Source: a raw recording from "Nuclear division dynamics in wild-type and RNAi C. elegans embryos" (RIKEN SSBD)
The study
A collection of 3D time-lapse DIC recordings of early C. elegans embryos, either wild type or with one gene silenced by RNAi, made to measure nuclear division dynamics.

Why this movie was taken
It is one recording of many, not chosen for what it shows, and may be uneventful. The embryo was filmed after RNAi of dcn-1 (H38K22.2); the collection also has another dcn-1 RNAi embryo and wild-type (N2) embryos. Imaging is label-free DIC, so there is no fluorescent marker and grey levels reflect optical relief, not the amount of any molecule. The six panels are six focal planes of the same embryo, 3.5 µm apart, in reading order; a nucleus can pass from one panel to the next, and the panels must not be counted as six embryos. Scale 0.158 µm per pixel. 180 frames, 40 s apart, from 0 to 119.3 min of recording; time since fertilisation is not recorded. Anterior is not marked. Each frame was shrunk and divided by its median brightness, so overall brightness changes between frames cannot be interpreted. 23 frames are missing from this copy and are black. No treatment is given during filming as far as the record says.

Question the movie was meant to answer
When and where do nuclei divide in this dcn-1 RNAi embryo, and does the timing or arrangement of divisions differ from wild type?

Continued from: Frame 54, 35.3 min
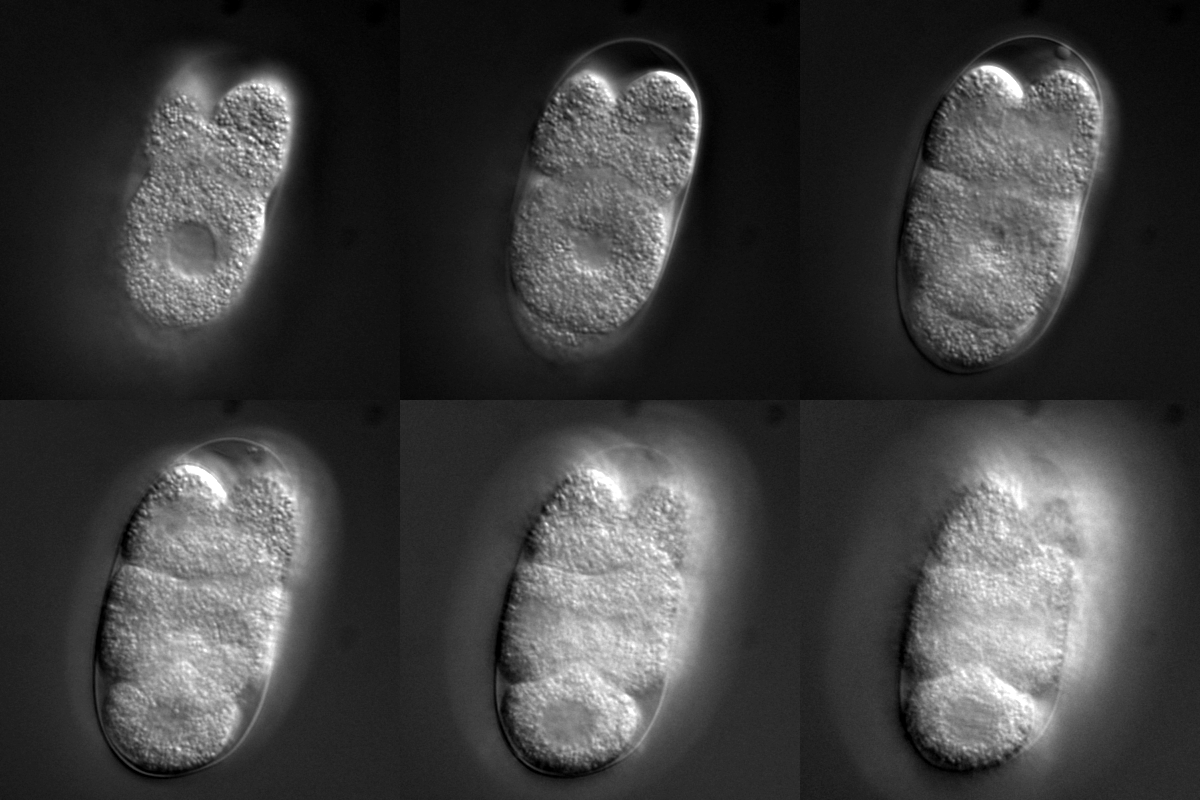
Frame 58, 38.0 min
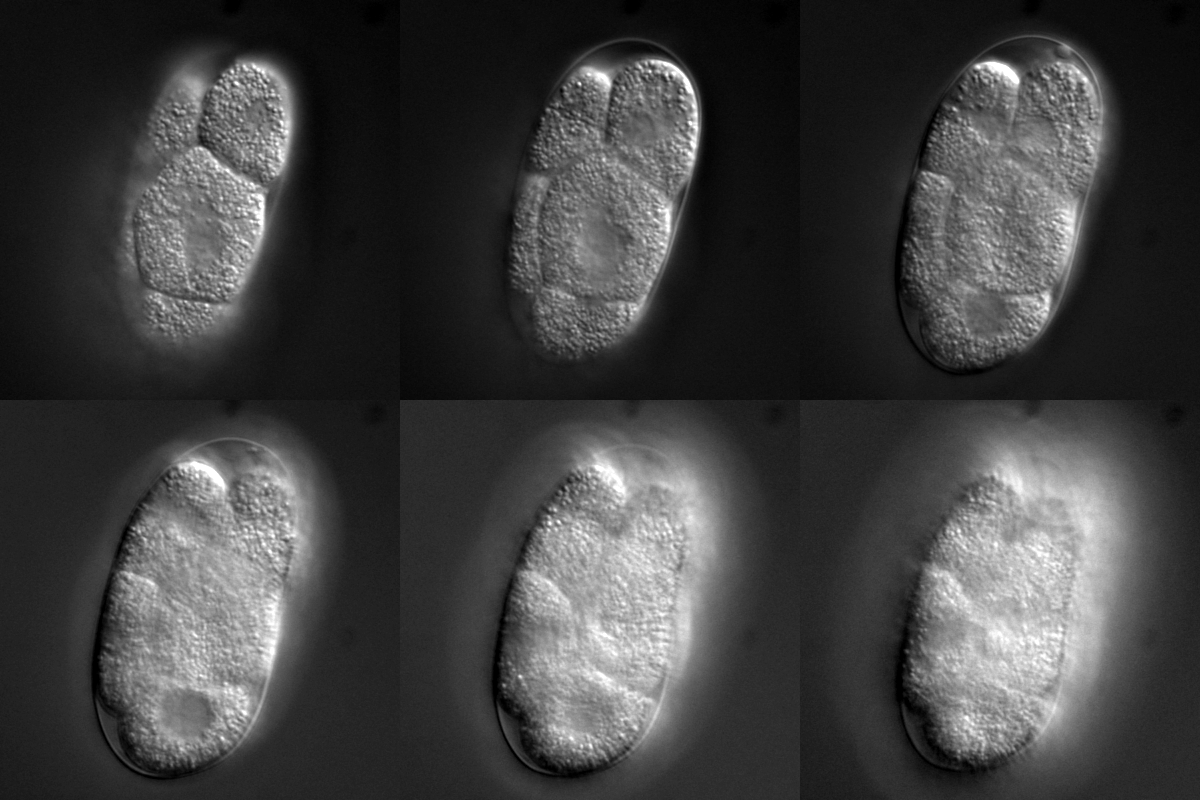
The embryo reaches the six-cell stage as ABp cleaves across the long axis. At 36.0 min a new boundary splits its deep, transverse cell; by 36.7 min the daughters slide past each other, leaving an oblique boundary. One moves toward ABa's daughters while the other pushes posteriorly and, by 37.3 min, wedges beside EMS in shallower planes. ABa's furrow has deepened into a close contact, with its daughters also offset.

In wild type, cortical actomyosin flows skew these divisions, placing left daughters anterior. The advanced ABp daughter would be ABpl, giving normal handedness, only if the shallow ventral side faces the viewer in an unmirrored image.

EMS's nuclear disc blurs from about 36.7 min and becomes a lengthened yolk-poor zone, so its envelope is probably breaking down; a long-axis spindle is likely, not resolved. P2's nucleus remains a clear disc, now shallower, probably displaced by the ABp daughters. The AB–EMS–P2 order persists despite dcn-1 RNAi.

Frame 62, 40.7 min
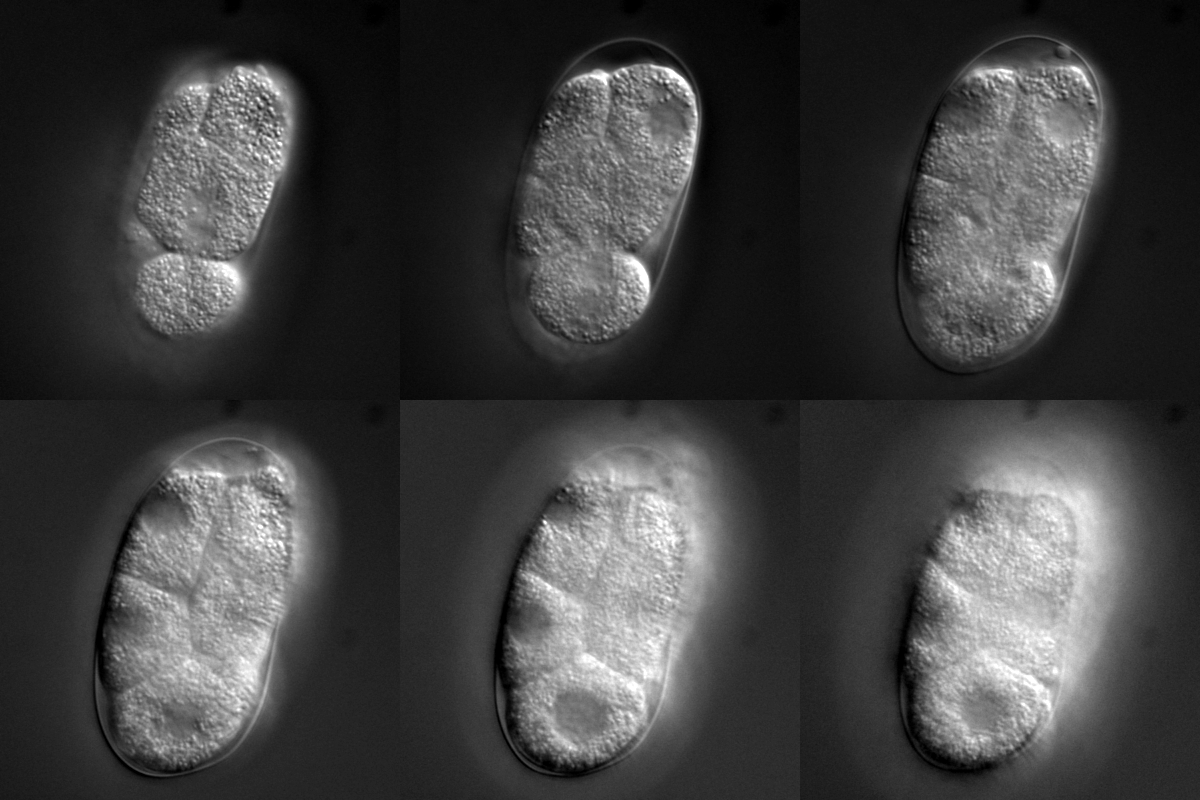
EMS divides along the long axis into anterior MS and posterior E, bringing the embryo to about seven cells. Its yolk-poor spindle zone is lengthwise at 39.3 min, and by 40.0 min a rounded E bulges out at the posterior end of the shallow planes. Furrowing is therefore fast, although the deeper part may still be closing. The division orientation confirms the long-axis EMS spindle suspected earlier. In other embryos, Wnt and Src signals from P2 orient this spindle and specify E as the gut precursor; those signals are not visible here.

P2 disappears from the shallow planes and its nucleus shifts deeper, probably because E pushes it dorsally. Its nuclear disc remains intact, so P2 is still the last of the four-cell-stage blastomeres to divide.

Nuclei have re-formed in both ABa daughters and at least one ABp daughter, while ABa's daughters flatten together and their anterior notch becomes shallower. EMS cleaves about 4–5 min after ABa began furrowing, so division order and axis remain normal-looking despite dcn-1 RNAi.

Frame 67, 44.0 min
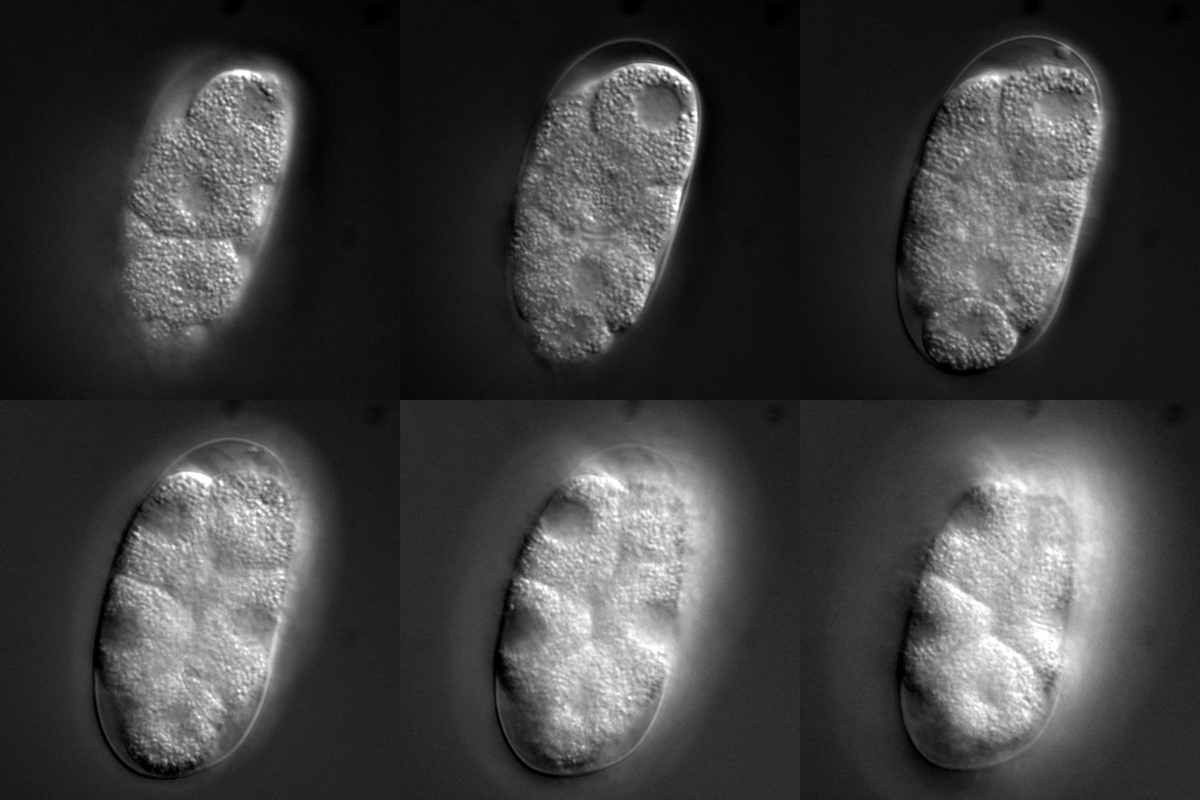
P2 divides, bringing the embryo to the eight-cell stage: a large, deep C and a smaller P3 at the posterior pole. P2's nucleus shrinks and blurs between 42.0 and 42.7 min, so its envelope is probably breaking down. By 43.3 min a small cell emerges beneath E in shallower planes, and by 44.0 min it is distinct, with a smooth disc that is probably its re-forming nucleus. C's chromatin probably lies in the faint patch in the deepest plane. The placement of P3 ventrally against E and C dorsally matches wild type, where P2's polarity reverses so that the germline daughter forms next to the gut precursor.

MS and E now have clear nuclei, and E has flattened onto MS. A nucleus is also visible in each ABp daughter. The shallow ABa daughter bulges at the anterior end as its contacts shift, but keeps its nucleus.

P2 cleaves about 3 min after EMS. Lineage order and unequal germline division therefore persist despite dcn-1 RNAi; smaller delays need N2 comparison.

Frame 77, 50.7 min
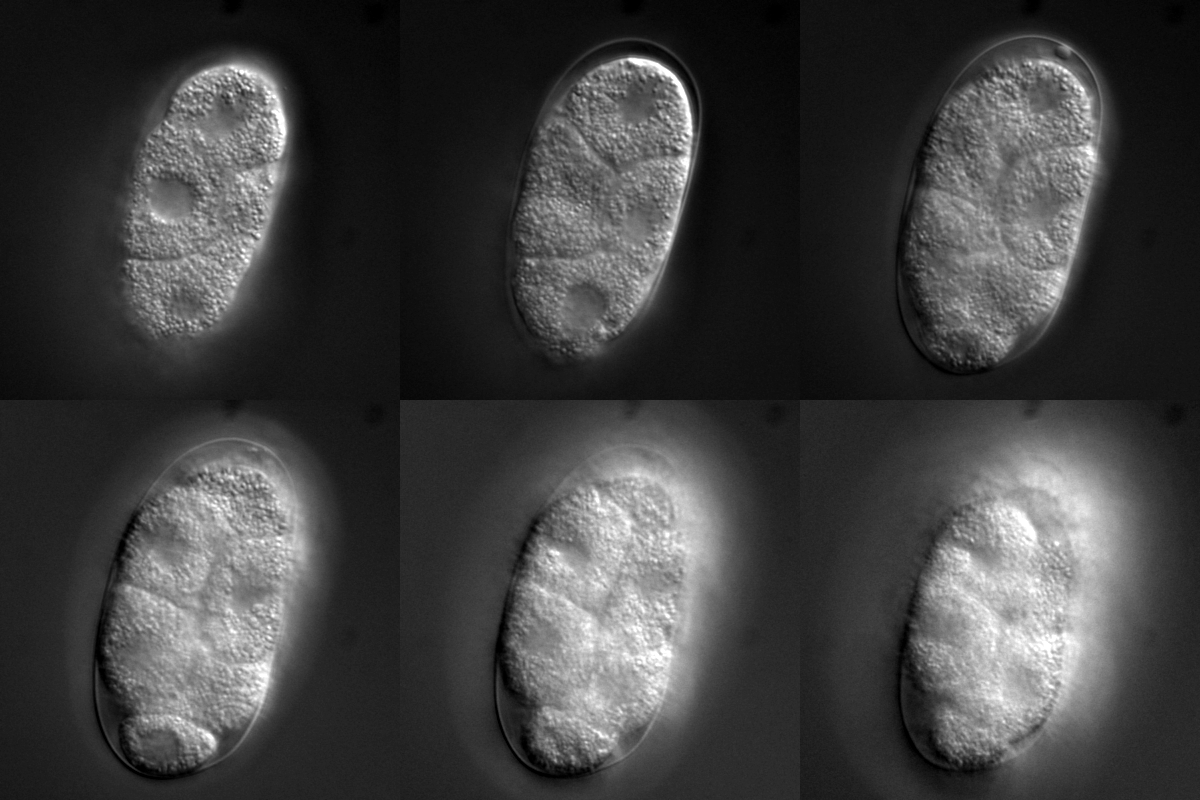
The four AB granddaughters are preparing for, and probably beginning to enter, their next mitosis as a group, ahead of MS and E. Their nuclei enlarge through interphase. Both ABa daughters keep broad discs until 49.3 min, but by 50.7 min these have shrunk and blurred, consistent with envelope breakdown, while the deep ABa daughter rounds up. An ABp daughter's disc also fades. The other is harder to judge, and no new furrow is clear, so the embryo remains at eight cells.

This comes about 17 min after ABa's envelope breakdown, versus about 14 min between AB's and ABa's. That modest lengthening is expected as early AB cycles slow, but N2 timing is needed to detect a dcn-1 effect.

MS and E retain sharp nuclei, and P3 retains its disc; C's state is unclear. C has flattened against its neighbours. Between 49.3 and 50.7 min P3 shifts deeper as E's nucleus becomes visible in the shallowest plane, suggesting real repacking, since a focus change would move both the same way.

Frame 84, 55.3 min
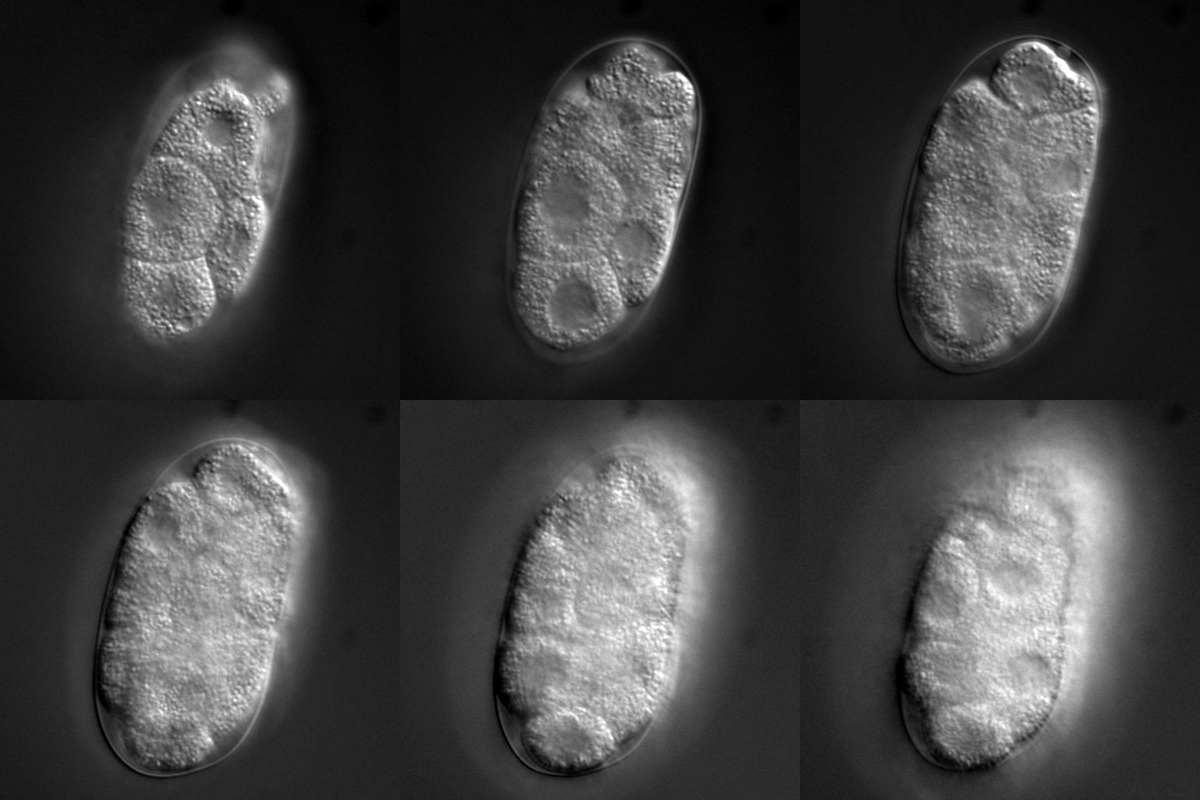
The AB lineage completes most or all of its third wave of cleavage, bringing the embryo to about 12 cells while MS, E and P3 remain undivided. The shallow ABa daughter indents at 51.3 min, and by 52.0 min it separates into a cell at the anterior pole and a shallower one touching MS, confirming the suspected mitotic entry. A rounded ABp descendant also emerges beside MS, then spreads posteriorly along E, probably as cortical tension relaxes and adhesion returns. Nuclei have re-formed in several daughters, including two in the deepest plane, but the deep furrows are too poorly resolved to prove that all four divided.

Cleavage comes about 17 min after ABa's, matching the earlier estimate of a modestly slower cycle.

MS becomes rounder, with a large, intact nucleus, perhaps approaching mitosis; E's is also intact. MS, E and P3 all lie slightly deeper, so crowding or focus drift could contribute. C remains uncertain. In wild type, MS now induces some ABa descendants through Notch; only the contact is visible here. AB synchrony persists despite dcn-1 RNAi.

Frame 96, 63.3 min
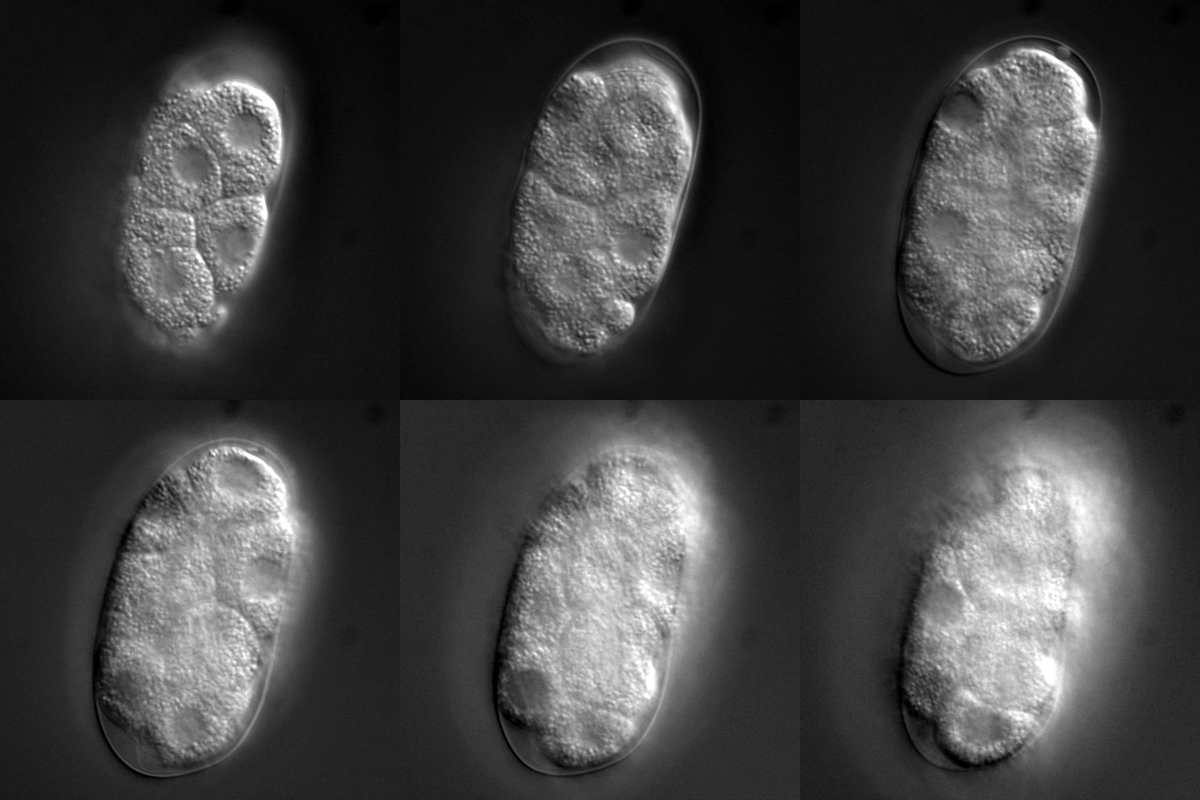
MS and then E divide while the AB descendants remain in interphase, so the embryo has about 14 cells. MS's nucleus has blurred by 56.7 min, and MS is cleaving at 57.3 min, when E still has a nucleus. At 58.7 min E's nucleus is gone and a smooth, yolk-poor zone runs lengthwise through the stretched cell, so its spindle lies along the long axis. By 60.6 min E too has divided, and nuclei have re-formed in this ventral territory. MS thus leads E by roughly 2 min; they cleave about 17–18 and 19–20 min after birth. Their daughters are probably MSa, MSp, Ea and Ep, though tracking across missing frames leaves this tentative.

C enters mitosis next. A large posterior cell in the deep planes has rounded up by 60.6 min, its nuclear disc fades at 62.0 min, and by 63.3 min it holds a lengthwise smooth zone, probably its spindle, without a clear furrow. P3 keeps its nucleus at the posterior pole, fitting the germline's slower cycle.

Large AB nuclei show that this lineage has not begun its next mitosis. The usual MS–E–C–P3 order therefore appears preserved despite dcn-1 RNAi.

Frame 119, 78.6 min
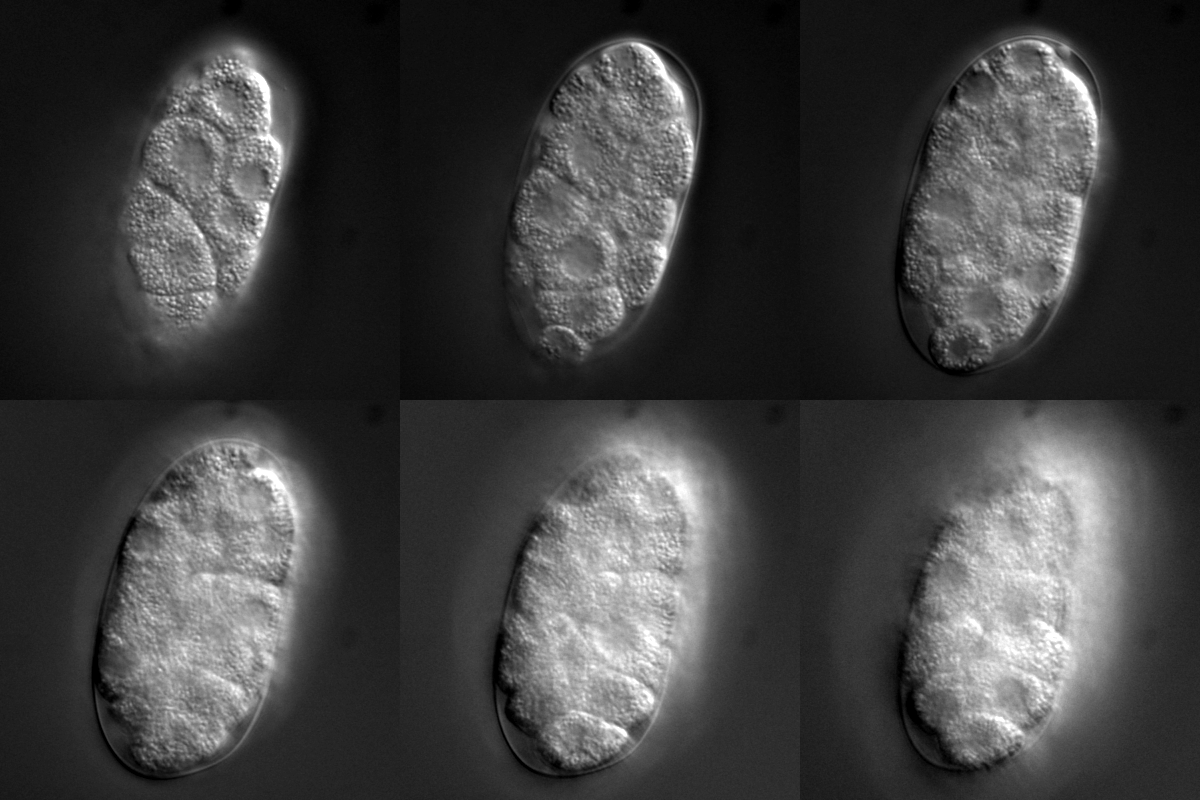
The AB lineage completes most of its fourth wave of cleavage, taking the embryo toward the 24-cell stage. Large AB nuclei blur at about 69 min, cells furrow at 70.0–71.3 min, and smaller cells with re-formed nuclei fill the anterior and one flank by 73–76 min. This is about 19 min after the previous AB wave, continuing the gradual lengthening; not every deep division can be counted.

C divides first, its lengthwise spindle zone giving way by 64.6 min to two cells, one a round bulge on the deep posterior side. P3 divides at 70.0–70.6 min along the depth axis: a small cell emerges on its ventral side and a larger sister stays deeper. By size and position the small one is probably P4, the germline founder, and its sister D. P3's cycle is thus about 27 min, slower than AB's.

The large cells taken as MS and E daughters remain undivided. The posterior shallow one, probably Ea, loses its nucleus from the shallowest plane by 78.6 min, but the disc is clear one plane, 3.5 µm, below, so it has moved inward rather than entered mitosis. This could be an early step of gut-precursor ingression, expected around now. Lineage-specific asynchrony still persists despite dcn-1 RNAi.

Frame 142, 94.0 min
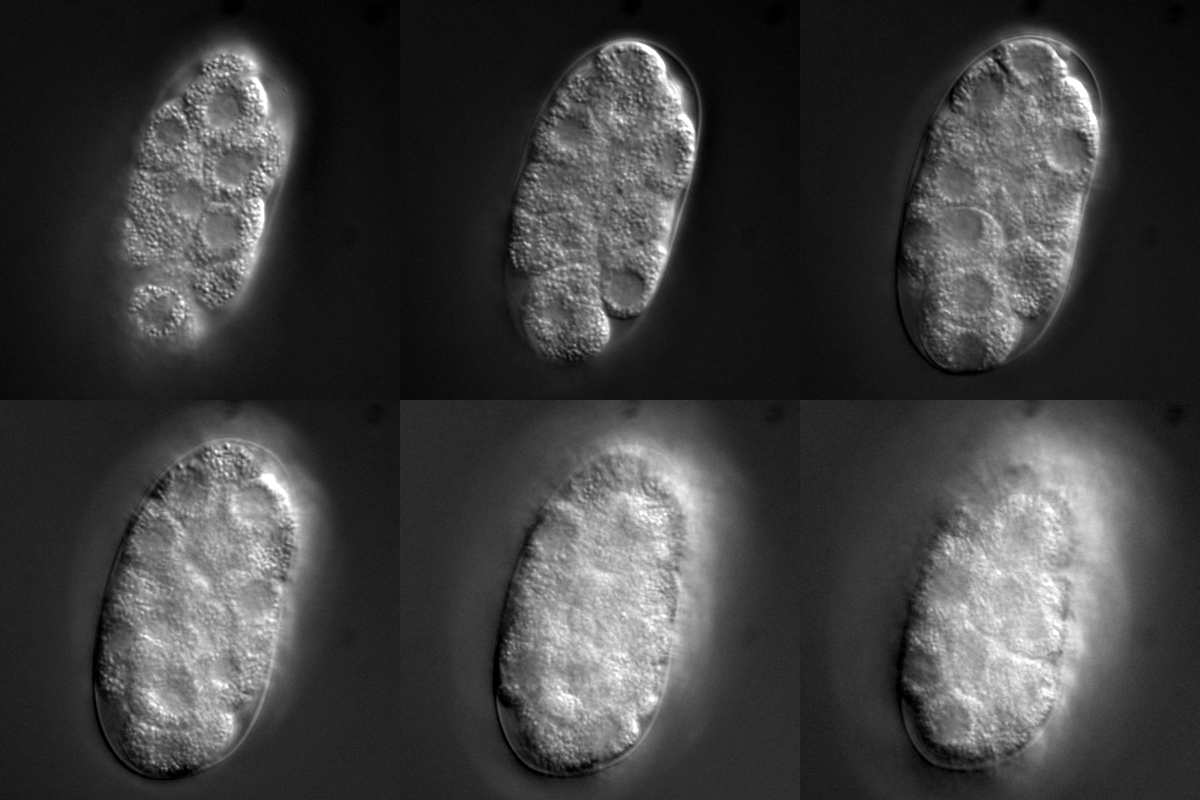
Gut-precursor ingression is probably under way, marking the start of gastrulation. The last large shallow cell, the likely Ea, keeps its nucleus, which lies in the second plane at 80 min and the third by 86 min, while its ventral outline is lost after about 84 min. By 94.0 min two large nuclei lie in a lengthwise row in deeper planes, as expected for Ea and Ep. Neither has divided some 34 min after E cleaved, fitting the long gut-precursor cycle, though lineage is not traced continuously. In wild type, Ea and Ep internalise from the 26-cell stage (PMC3583717), pulled in by apical myosin-driven constriction while neighbours close over them.

The two presumed MS daughters divide together. The more anterior large cell holds a stretched spindle zone at 80.0–80.6 min and has given way to smaller cells by 81.3 min, about 23 min after MS cleaved; its neighbour follows over the same minutes.

The small presumed P4 shifts from the posterior pole onto the ventral surface from about 86 min, reaching the shallowest plane as the gut precursors sink. This opposite movement rules out a simple focus change.

Visible AB nuclei have enlarged, and no new synchronous wave is evident. Cell-cycle differences and inward movement therefore appear preserved despite dcn-1 RNAi.

